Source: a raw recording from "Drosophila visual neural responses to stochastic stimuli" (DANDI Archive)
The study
The authors image neurons of the motion-detection circuit in the optic lobe of living fruit flies by two-photon microscopy during visual stimulation. They alter ion channel expression in single cell types to ask how the timing of excitatory and inhibitory inputs sets the speed tuning of the direction-selective T4 and T5 cells.

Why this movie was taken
It is one of many recordings, collected to measure responses of individual cell types with and without the manipulations; it was not chosen for what it shows and may be uneventful. It shows axons of Mi1, an excitatory medulla input to T4, in a female fly expressing the bacterial sodium channel NaChBac in Mi1. GCaMP6f (single grey panel) brightens as calcium rises. The clip covers raw frames 1-780 of 11577, 4 averaged per frame: 195 frames, 0 to 59.69 s, assuming 13 Hz (the series header says 3 Hz, taken to be an error). Averaging hides faster changes. What was shown to the fly during the clip is not stored. Horizontal stripes or uniform flicker are probably stray stimulus light. Stored frames appear already motion-corrected, so jumps and black margins can occur; 6 raw frames were moved back. Smoothing 1 px, fixed contrast, enlarged 2x; bleaching not corrected. Scale not recorded; orientation may be rotated or mirrored.

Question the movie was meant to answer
How does calcium in Mi1 axons expressing NaChBac vary over time and place during a visual-stimulus session?

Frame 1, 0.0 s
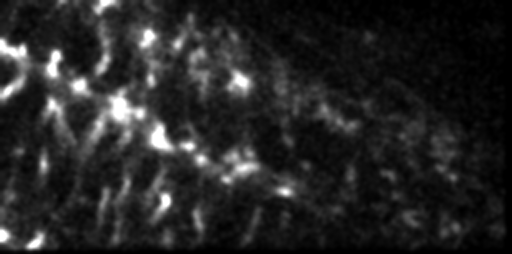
Mi1 neurons are columnar cells of the medulla, roughly one per visual column. Work elsewhere shows that each takes input from lamina neurons, mainly L1, in the outer layers, branches again around layer 5, and ends in layers 9 and 10, where its cholinergic terminals excite T4 dendrites. Mi1 depolarises to light increments with mostly graded voltage changes, and calcium entering its terminals drives transmitter release. NaChBac adds a voltage-gated sodium current that inactivates 10 to 100 times more slowly than native channels and commonly produces plateaus longer than 100 ms (PMC12487611), so it could amplify or prolong depolarisations, or even let the cells fire regeneratively. The recording asks how that shows up as GCaMP6f calcium in the axons.

Here many Mi1 cells are cut in one plane. Thin, roughly parallel neurites, probably the columnar axons, run up to a slanting row of bright swellings that looks like one synaptic layer, with more arbors on its far side. I cannot assign layer numbers from this frame. Swellings are much brighter at one end of the row than at the other, where arbors are barely visible. Brightness mixes calcium with sensor level, neurite thickness and focal depth, so the strongest swellings may be active or merely large. This frame is therefore a starting reference, not a known resting state; only change over time can reveal activity.

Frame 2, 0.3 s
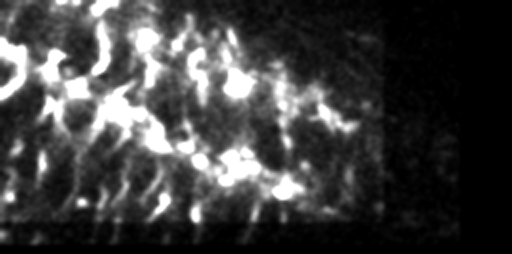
Calcium probably rose across many Mi1 columns within about 0.3 s, suggesting near-synchronous depolarisation that opened voltage-gated calcium channels in their arbors. The row of swellings and the arbors beyond it brighten strongly, many to saturation, and a barely visible neurite toward the dim end becomes a beaded string of varicosities. Several thin axons below the row change much less, so calcium entry seems concentrated at synaptic swellings; a uniform gain change would not easily produce this.

Most structures keep their shape and place, which favours calcium over refocusing, but the margins show a large alignment shift, so some axial movement remains possible. Losses at the edges come from incomplete frame overlap and do not indicate falling calcium.

A shared trigger, perhaps a light increment, would explain the synchrony. NaChBac could amplify it, but nothing here separates that from ordinary Mi1 responses. Swellings at the brighter end were already strong in the first frame, some of them saturated, so those columns may have been partway up this rise, whereas the arbors toward the dimmer end have clearly just been recruited.

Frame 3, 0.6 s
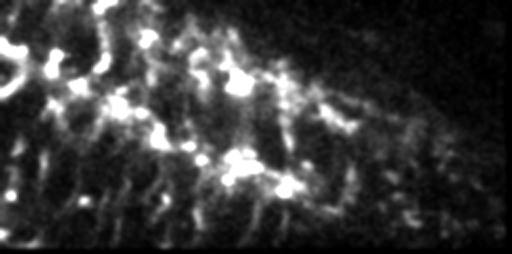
Calcium probably fell in the Mi1 columns at the brighter end of the row while staying high in columns toward the dimmer end. In the falling columns, merged swellings shrink back to separate cores, and the fine processes between them and the axons below fade. The beaded neurite and its neighbouring swellings stay bright, and a thin process beyond them brightens slightly. A fall within about 0.3 s fits calcium extrusion and GCaMP6f's fast decay once depolarisation wanes, so those columns show no long plateau. The lag between columns could reflect stimulus position or cell-to-cell differences in NaChBac current, but one cycle cannot decide.

The alignment shift ended as brightness fell, so I gave movement in focus too little weight last time. The beaded neurite's persistence argues against a simple return to the first plane. Faint arbors reappearing at the far dim end reflect restored frame overlap, not new activity.

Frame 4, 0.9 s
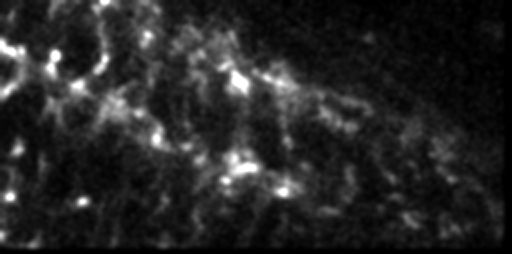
Calcium now probably falls across nearly all the active Mi1 columns, including those toward the dimmer end that had stayed high. The beaded neurite fades to a faint string, its bright neighbour dims, and the swellings along the row shrink to small cores with dim surroundings. The axons below fade too, so the decline is not confined to synaptic swellings. With the field still aligned and the main structures in place, calcium clearance is likelier than gross movement, though a small focus change remains possible.

The later columns stayed bright for roughly 0.3 to 0.6 s. NaChBac's slow inactivation, known from other work, could sustain depolarisation that long, but so could a lasting or moving stimulus plus GCaMP6f decay.

A few compact spots below the row barely dim; they may be thick or poorly responsive neurites, or still near saturation. Arbors at the far dim end hold steady or brighten slightly, too weakly to call a travelling response.

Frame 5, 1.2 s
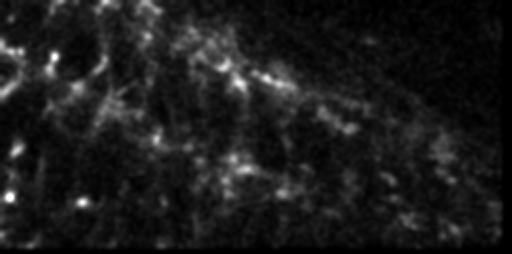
Calcium keeps falling in most active Mi1 columns, so the shared rise looks like a transient that clears over several hundred milliseconds rather than a long NaChBac-held plateau. Clusters along the row that were saturated at 0.9 s drop to moderate, separate varicosities, the large swelling beyond them shrinks, and the thin processes linking the two nearly vanish. Extrusion and buffering, slowed in the readout by GCaMP6f's own decay, would probably suffice; a weak residual sodium current cannot be excluded.

The decline is uneven. A short beaded stretch beside the shrinking swelling stays about as bright, which argues against a uniform loss of signal. Its calcium may clear more slowly or still be driven, though fine branches that look sharper elsewhere hint at a slight focus change.

The compact spots below the row hold again, including one well below saturation, so saturation alone does not explain their steadiness. Arbors at the far dim end also change little.

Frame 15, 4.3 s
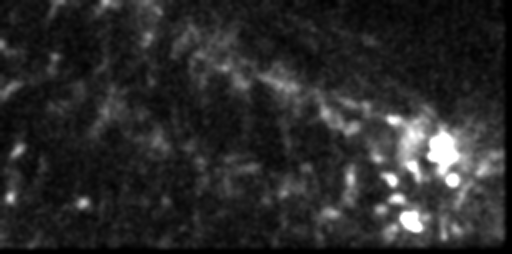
A separate group of Mi1 columns, at the far dim end, now undergoes a large calcium rise. The columns active earlier drifted down until 3.7 s; then, within about 0.6 s, the far-end arbors went from faint to saturated. The same faint structures brighten in place, so calcium entry is far likelier than refocusing. Swellings in the row and below it light up together, suggesting that depolarisation spreads through whole cells; the haze around them is probably partly out-of-focus light.

The background lifts across the whole field in the same frames, even in unlabelled tissue and the gaps between axons. If this is stray stimulus light, the cells respond within about 0.3 s of light onset, as expected of Mi1. The local rise is more than ten times the background offset, so the offset cannot explain it. A large lit area could still excite only these columns if only their receptive fields face it, or if NaChBac makes them more excitable than their neighbours. The row stretch nearest the group brightens only modestly.

The dim end was therefore quiet, not poorly labelled. The compact spots I called steady have also dimmed, so they probably clear calcium slowly, though slow focal drift could contribute.

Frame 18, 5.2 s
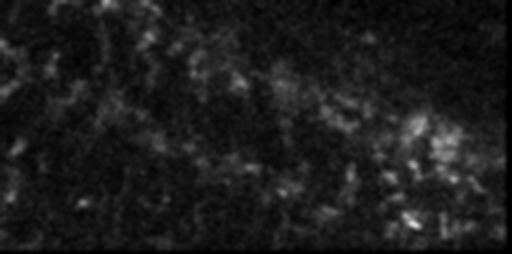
The far-end Mi1 columns are ending a brief calcium transient. Their calcium stayed high until 4.6 s, then fell steeply over about 0.6 s, leaving the large saturated arbor as a dim cluster of separate varicosities with roughly a quarter of its rise. The arbor beside it, toward the earlier-active columns, kept brightening until 4.6 s while the largest was already saturated. Neighbouring arbors therefore may not share one time course, though saturation hides the larger one's true peak.

Row swellings and the compact neurites below them decline together, as expected if depolarisation ends throughout these cells and calcium is pumped out. The lowest compact swelling stays brightest, perhaps because it loaded more calcium or clears it slowly.

The field-wide background lift persists at 5.2 s. If it is stimulus light, calcium falls while the light is still on, so the cells respond to the onset and then adapt, or NaChBac inactivates; the stimulus leaving is not needed. The response did not spread to the earlier-active columns. The mid-row beads and neighbouring loop, which had stayed above rest since the first transient, instead lose about half their remaining signal as the far end fires, which could mean inhibition or simply the end of a lingering calcium load.

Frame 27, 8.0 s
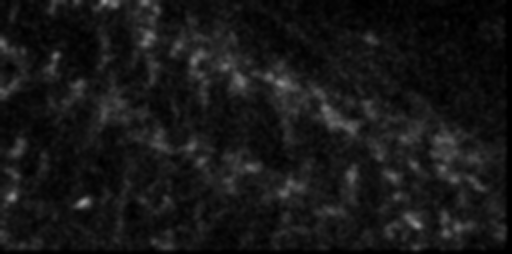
The far-end Mi1 columns settle back to low calcium, but not all at the same pace. The large cluster and the compact swellings below it have lost nearly all of their excess by about 5.8 s. The neighbouring elongated arbor clears more slowly, keeping a small excess until about 7.4 s, which strengthens the idea that neighbouring arbors have different time courses.

A tail this long probably outlasts GCaMP6f's own decay. It could reflect slow calcium clearance from a heavily loaded arbor, or weak depolarisation prolonged by NaChBac or continuing input; a small focus change could also contribute.

The field-wide background drops back at about 6.0 s, roughly two seconds after it rose, and takes part of the apparent brightness of every structure with it, so that step is not calcium clearance. If it marks the end of stimulus light, these cells show no second rise at light-off, in keeping with an ON response.

At 8.0 s, swellings in the middle of the row, among the earlier-active columns, brighten modestly just as the background begins to lift again. A new calcium rise may be starting there, but one frame is not enough to tell it from flicker.

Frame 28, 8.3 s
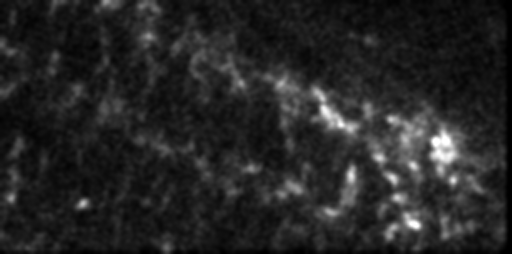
The far-end Mi1 columns begin a second calcium rise four seconds after their first, so they can be depolarised again soon after the slow tail has settled. Within about 0.3 s the large cluster goes from dim to partly saturated varicosities. The compact swellings below it, an upright neurite and the adjoining stretch of the row brighten in place alongside it, so several neighbouring cells are probably recruited almost together. Fast calcium entry through voltage-gated channels fits this better than refocusing.

The background lifts across the whole field at the same moment, as it did with the first event. If that is stray stimulus light, both events follow light onset within about 0.3 s, which favours a repeating visual drive over free-running NaChBac firing, although NaChBac may set how large the response is.

The mid-row brightening I flagged at 8.0 s has grown, by more than the background offset in the beads and the upright process below them. Those columns probably join the response weakly, with much smaller calcium entry than at the far end, while the row at the opposite end barely rises beyond the offset.

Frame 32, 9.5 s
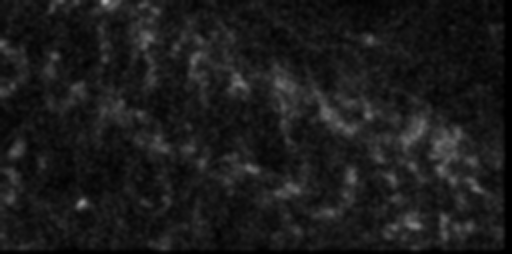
The far-end Mi1 columns complete their second calcium transient quickly, reaching their highest visible level near 8.6 s and approaching background by 9.5 s. The large arbor is partly saturated at the peak, has lost much of its signal by 8.9 s and is a faint cluster by 9.2 s, while the compact swellings and upright neurite decline with it. The elongated arbor beside it again rises later, with just over half its rise at 8.3 s when the large one already has about four fifths, and it falls slightly more slowly. That repeated lag suggests a later input or different intrinsic timing between neighbouring cells.

The field-wide background stays lifted throughout this fall. If it is stimulus light, these cells signal its onset and then adapt or inactivate while it is still on.

The elongated arbor's tail is shorter than after the first event, so slow clearance is not a fixed property of these arbors; the earlier tail more likely reflected a heavier calcium load or prolonged depolarisation. The adjoining row stretch joined in more strongly this time. Such varied recruitment fits changing excitability or a changing stimulus. Distant columns change little beyond the background, so the fall is not a general loss of signal.

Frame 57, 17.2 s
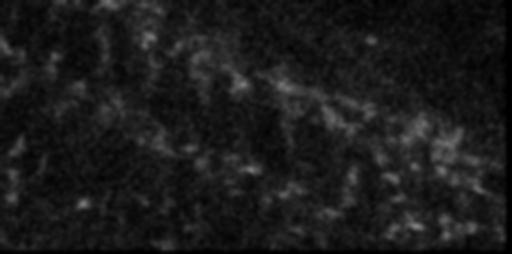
The far-end Mi1 columns produce two more calcium transients, peaking at about 12.6 and 16.6 s, so they now respond every four seconds. After the remaining excess of the second event clears by about 10.8 s, both arbors, the compact swellings, the upright neurite and the adjoining row stretch rise together within about 0.3 to 0.6 s, then lose most of the signal within a second. The modest brightness at 13.5 and 17.2 s is the tail of these events. Their peaks reach about two thirds of the second event in the large arbor, and the compact swellings respond less too, so calcium entry per response has fallen, perhaps through adaptation or fewer available sodium channels.

Each rise begins as the background lifts across the whole field. The first of these lifts lasts about two seconds, and calcium is nearly back to rest before it ends, with no response as it ends. If the lift is stray stimulus light, this is a transient ON response locked to a two-seconds-on, two-seconds-off cycle. The mid-row beads and an upright process below them brighten weakly at each onset. NaChBac evidently does not hold these cells at persistently high calcium.

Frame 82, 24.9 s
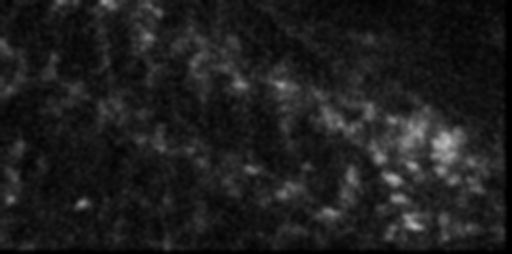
The far-end Mi1 columns undergo two more calcium rises, peaking at about 20.6 and 24.6 s, with low calcium between them. Each time the large arbor, its elongated neighbour, the adjoining row stretch and the compact swellings rise together within 0.3 to 0.6 s. The first is the weakest response so far, about half the size of the one at 8.6 s in the large arbor, and it is nearly gone by 21.5 s. The second is larger in both the arbor and the compact swellings and is already falling at 24.9 s. The elongated arbor again reaches its peak proportion a little later and falls a little more slowly.

Both rises start as the background lifts across the whole field, even outside the labelled layer, exactly four seconds apart. The first lift lasts about two seconds, well beyond the calcium peak. If it is stray stimulus light, a repeating visual stimulus probably drives these columns, making purely spontaneous NaChBac firing less likely. The offset adds to the apparent rise but cannot explain its local strength. Because the timing is fixed while the amplitude varies, the variation more likely lies in adaptation, cell excitability or sodium-channel availability than in a wandering rhythm; a slight focus shift may contribute.

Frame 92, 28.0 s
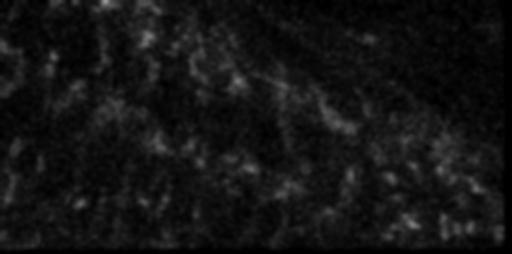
The far-end Mi1 columns end their latest calcium transient quickly and then rest at low calcium. Between 24.9 and 25.5 s the large arbor, its elongated neighbour and most compact swellings lose most of their excess together, probably as depolarisation ends and pumps clear calcium. A small remainder fades by about 26 s, after which changes stay within flicker. The elongated arbor falls only slightly more slowly than the large one, so any difference in clearance between them is now small.

The field-wide background stays lifted at 25.5 and 25.8 s and drops by about 26.2 s. If it is stray stimulus light, calcium fell while light was still present, which suggests a response to light onset followed by adaptation or NaChBac inactivation. No calcium rise follows the drop, so these cells do not respond visibly to light-off. The lowest swellings and adjoining row stretch remain visible, so this is not wholesale focus loss, although the sharper thin process along the row at 28.0 s hints at slight axial movement.

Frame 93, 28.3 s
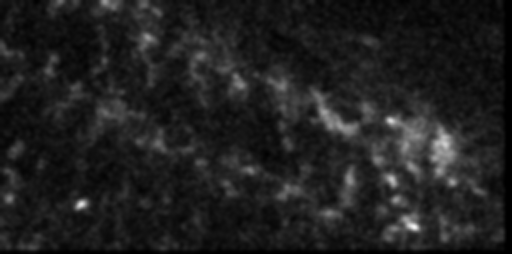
The far-end Mi1 columns begin another calcium rise, going from rest to clearly elevated within about 0.3 s, as expected if a fresh depolarisation opens voltage-gated calcium channels. The large cluster, the arbor beside it, the adjoining row stretch and the compact swellings below brighten in place, and a small spot at the outer edge of the arbors appears from near background. None of the arbors is saturated, so this is either a weaker response or one caught early.

It follows the onset of the previous event, at about 24.3 s, by four seconds, and the field-wide background lifts with it. If that is stray stimulus light, the response starts close to light onset, strengthening the case for a repeating visual drive, with NaChBac perhaps shaping amplitude.

A compact spot among the earlier-active columns also brightens well beyond the background offset, and the mid-row beads and the upright process below them rise slightly. Most other neighbours change by little more than the offset, so strong calcium entry stays confined to the far end.

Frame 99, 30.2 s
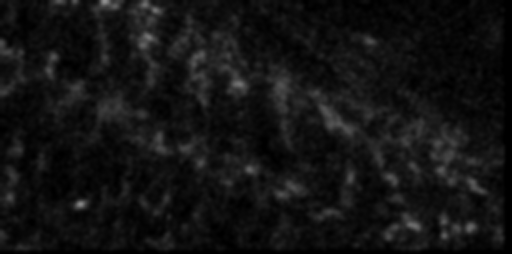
The far-end Mi1 columns complete a strong, brief calcium transient. Both neighbouring arbors, the outer spot and several compact swellings peak together near 28.6 s, partly saturated, at the highest level since the 8.6 s event in the elongated arbor and outer spot. They dim by 28.9 s, lose most of the rest by 29.2 s, and leave a small tail that is nearly gone by 30.2 s. Spread through arbors and swellings, this fits depolarisation of whole cells, followed by closing calcium channels and calcium extrusion.

The adjoining row stretch already had almost nine tenths of its rise at 28.3 s, when the large arbor had about half and the elongated one under 40 per cent. It still peaked with them at 28.6 s, so its cells rise earlier, perhaps because they saturate sooner or receive input first, rather than fading as the arbors peak.

The field-wide background stays lifted until 29.8 s and drops by 30.2 s. If this is stimulus light, calcium again fell well before it ended, favouring a transient response, with adaptation or NaChBac inactivation still possible. No second rise accompanies the drop.

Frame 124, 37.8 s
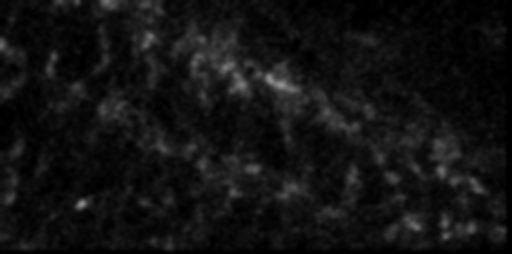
The far-end Mi1 columns stay at low calcium throughout, with neither arbors nor compact swellings rising when further four-second repeats would have been due, near 32.6 and 36.6 s. The field-wide background lifts have also stopped. If those were stray stimulus light, the drive has paused or changed, and the cells fall silent with it: strong support for the earlier responses being visual, and against a free-running NaChBac pacemaker at that rhythm.

Mid-row, a beaded neurite along the outer edge brightens gradually from about 32 s, more than doubling by about 37 s and easing slightly by 37.8 s. Varicosities in the neighbouring loop and a swelling in the lower row, perhaps part of the same columns, brighten with it, while nearly all other structures stay unchanged. A change in focal plane should dim some structures as it sharpens others, so a slow, local calcium rise is the likelier reading, perhaps weak depolarisation that NaChBac helps to sustain. It takes seconds rather than the 0.3 s of the earlier rises and follows no visible light onset. Local axial movement remains possible.

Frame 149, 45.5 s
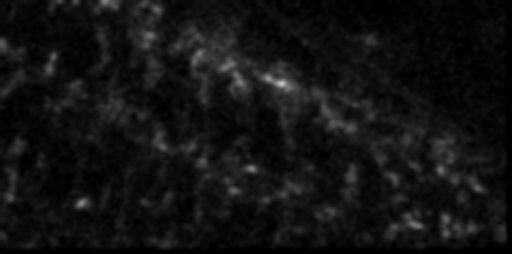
The far-end Mi1 columns fire a single calcium transient at 40.6 s, about twelve seconds after the last one and without any field-wide background lift at its start. The large arbor goes from rest to its peak in about 0.3 s, roughly as high as at 12.6 and 16.6 s. A compact swelling beneath it responds fully, and it has mostly cleared by 41.2 s. The elongated neighbour, outer spot and lowest swelling rise only partly, while the adjoining row stretch and upright neurite, recruited in every light-linked event, do not join. A smaller set of cells therefore depolarised, perhaps spontaneously through NaChBac's regenerative current, or from a small or dim stimulus that leaves no stray light. At other times these columns rest.

The mid-row beads stay bright until 40.6 s, drop to rest within about 0.6 s as the far end fires, and recover between about 42.5 and 44 s, being bright again at 45.5 s. The upright process beneath them, probably an axon, changes little, so this does not look like parts of an arbor trading places in focus. A slow local calcium rise that is cut short and then rebuilds is likelier, though the coincidence with the far-end event may be chance.

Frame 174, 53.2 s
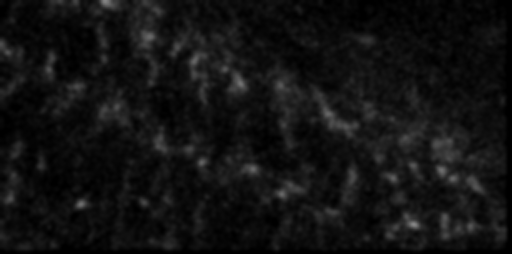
The far-end Mi1 columns stay at low calcium, with no large transient in any group. The arbors and compact swellings change only within flicker, extending their quiet to about twelve seconds, and no strong field-wide background lift appears. NaChBac therefore neither holds these cells at high calcium nor makes them fire steadily here, though the stimulus may simply be absent or ineffective.

The mid-row beads remain elevated until about 51 s, waxing and waning over several seconds with highs near 46 and 51 s, then fall by half to rest by 53.2 s. The neighbouring loop and a swelling in the lower row follow the same course, whereas the upright process below shows no consistent opposite change and the rest of the field is steady. That argues for a slow calcium fluctuation confined to a few columns, such as weak depolarisation sustained by NaChBac or by ongoing input, rather than for small axial movements. Its fall needs no preceding event at the far end, so the two groups are not tightly linked. A local change in focus cannot be fully excluded.

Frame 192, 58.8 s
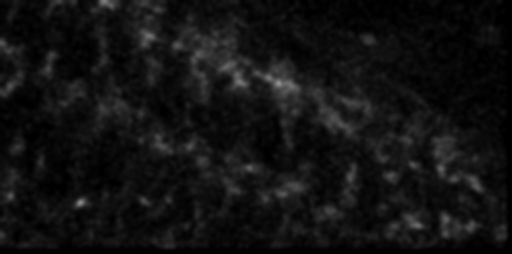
The far-end Mi1 columns remain at low calcium to almost the end of the clip. The large arbor brightens very slightly at about 53.5 s, by under a fifth of its 40.6 s response, and nothing else there rises clearly above flicker, so their quiet since that event now approaches 18 s. Expressing NaChBac evidently leaves these cells able to rest for long periods, although I cannot tell whether a stimulus was being shown.

The mid-row beaded neurite recovers between about 54 and 55 s and then persists, modestly bright, to 58.8 s. The upright process below it, probably an axon, is visible along with the beads at 55.1 and 58.8 s, so the two do not trade places as a focus change would require. This again favours weak, local calcium entry lasting seconds. The neighbouring elongated stretch becomes more diffuse, and a thin process appears on its outer side by 58.8 s, so slight axial movement may still contribute.

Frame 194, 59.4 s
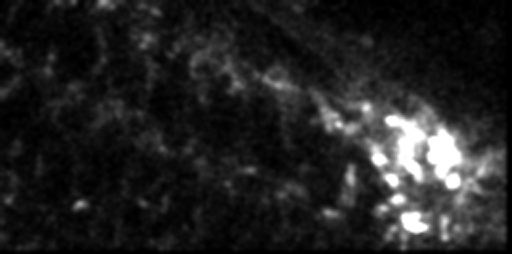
The far-end Mi1 columns break about 18 s of quiet with the strongest calcium rise so far, and it is not accompanied by a field-wide background lift. The large arbor and lowest compact swelling lead at 59.1 s, while the elongated neighbour is still diffuse. By 59.4 s both arbors and most swellings are heavily saturated, and the adjoining row stretch and upright neurite have brightened more modestly. The elongated arbor's delay recalls the earlier events and fits staggered depolarisation of neighbouring cells, by a moving feature or cell-to-cell differences in excitability.

Fine processes appear beside the large arbor, either newly loaded with calcium or brought into focus. Most earlier-active columns hold or dim, so recruitment stays local. Without a background lift, stray light does not tie this event to a stimulus. A regenerative, perhaps NaChBac-driven event is therefore plausible, as it was at 40.6 s, though that one recruited fewer cells; a stimulus that leaves no stray light could also explain it. Long rest might make either kind of response larger, if it lets sodium channels recover.

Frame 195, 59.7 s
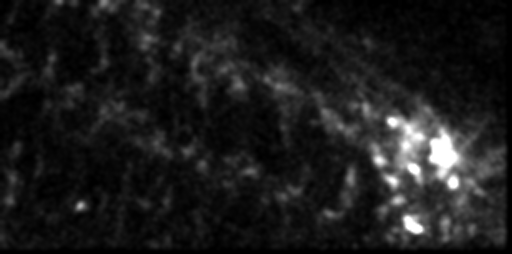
The far-end Mi1 columns are already clearing calcium within about 0.3 s of the peak. The adjoining row stretch and upright neurite fall furthest, losing more than half of their rise, while the elongated arbor and compact swellings lose roughly a quarter to a third as the arbor breaks up from a saturated mass into separate varicosities. The large arbor shrinks at its edges but stays partly saturated, which may hide a fall of its own, so its persistence beside the elongated arbor does not show that the two responses differ in duration. Cells at the edge of the active group therefore seem to have the briefest response, as expected if they receive weaker drive or load less calcium.

The general decline is consistent with depolarisation waning throughout the cells. The mid-row beads and loop also become dimmer and more diffuse, the beads falling by about a quarter just after the far end fires; this could be a real calcium change or a slight focus change. Other distant columns hold, arguing against general signal loss. The tail falls outside the clip, so a NaChBac-prolonged plateau in the large arbor cannot be ruled out.

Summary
Mi1 cells carry light-increment signals to T4; depolarisation lets calcium into their arbors and terminals, driving transmitter release. Here they rested at low calcium, broken by local transients. Columns at the initially bright end were already elevated at 0.0 s, peaked near 0.3 s, mostly cleared by 1.2 s and showed no comparable rise again.

The far-end columns then dominated. Seven transients peaked at 4.6, 8.6, 12.6, 16.6, 20.6, 24.6 and 28.6 s, each starting with a field-wide background lift that lasted two seconds and recurred every four. If that is stray stimulus light, these are transient ON responses: calcium rose within 0.3-0.6 s of onset, mostly fell within a second while light stayed on, and did not rise at light-off. After the lifts stopped, the group fired only at 40.6 s, in fewer cells, and at 59.4 s, in the strongest event, neither with such a lift. From about 32 s a few mid-row columns also showed a slow, weak rise lasting seconds, probably calcium.

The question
The movie answers this in good part. Calcium in NaChBac-expressing Mi1 axons varied as brief, local transients on a low baseline: one group at first, then the far-end group seven times in step with probable stimulus light and twice without it. NaChBac does not hold calcium persistently high.

NaChBac's contribution cannot be isolated. Another NaChBac fly also gave a broad response during a two-second lift, then large events 8-11 s apart in one block of columns, without such lifts. Two control recordings showed no events of that size, but their signal and alignment were too poor to prove a difference. In other fly neurons NaChBac gives depolarisations over 100 ms long, yet can lower excitability (PMC12487611). Stimulus content is missing, and saturation, possible focus changes and averaging limit amplitude and timing.

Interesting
First, nearly the same far-end arbors fire with and without probable stimulus light. Light-locked events could be ordinary Mi1 responses; the 40.6 and 59.4 s events could be regenerative, or driven by stimuli that leave no stray light. I am confident of the timing, not the cause. Recording in darkness, with matched controls, would test this.

Second, the elongated arbor lags the large one in the rise of every light-linked event where saturation allows comparison, and falls slightly more slowly. Unequal NaChBac current or input timing could explain this. Confidence is fairly high for the lag. Faster voltage imaging and measuring NaChBac level per cell could separate them.

Third, the slow mid-row signal drops as the far end fires at 4.6 and 40.6 s, and dims again at 59.7 s, but also falls near 52 s with no large event. Inhibition between columns is one guess; a local focus change or chance is another. Confidence is low. A calcium-insensitive red marker would exclude focus, and activating single columns would test inhibition.

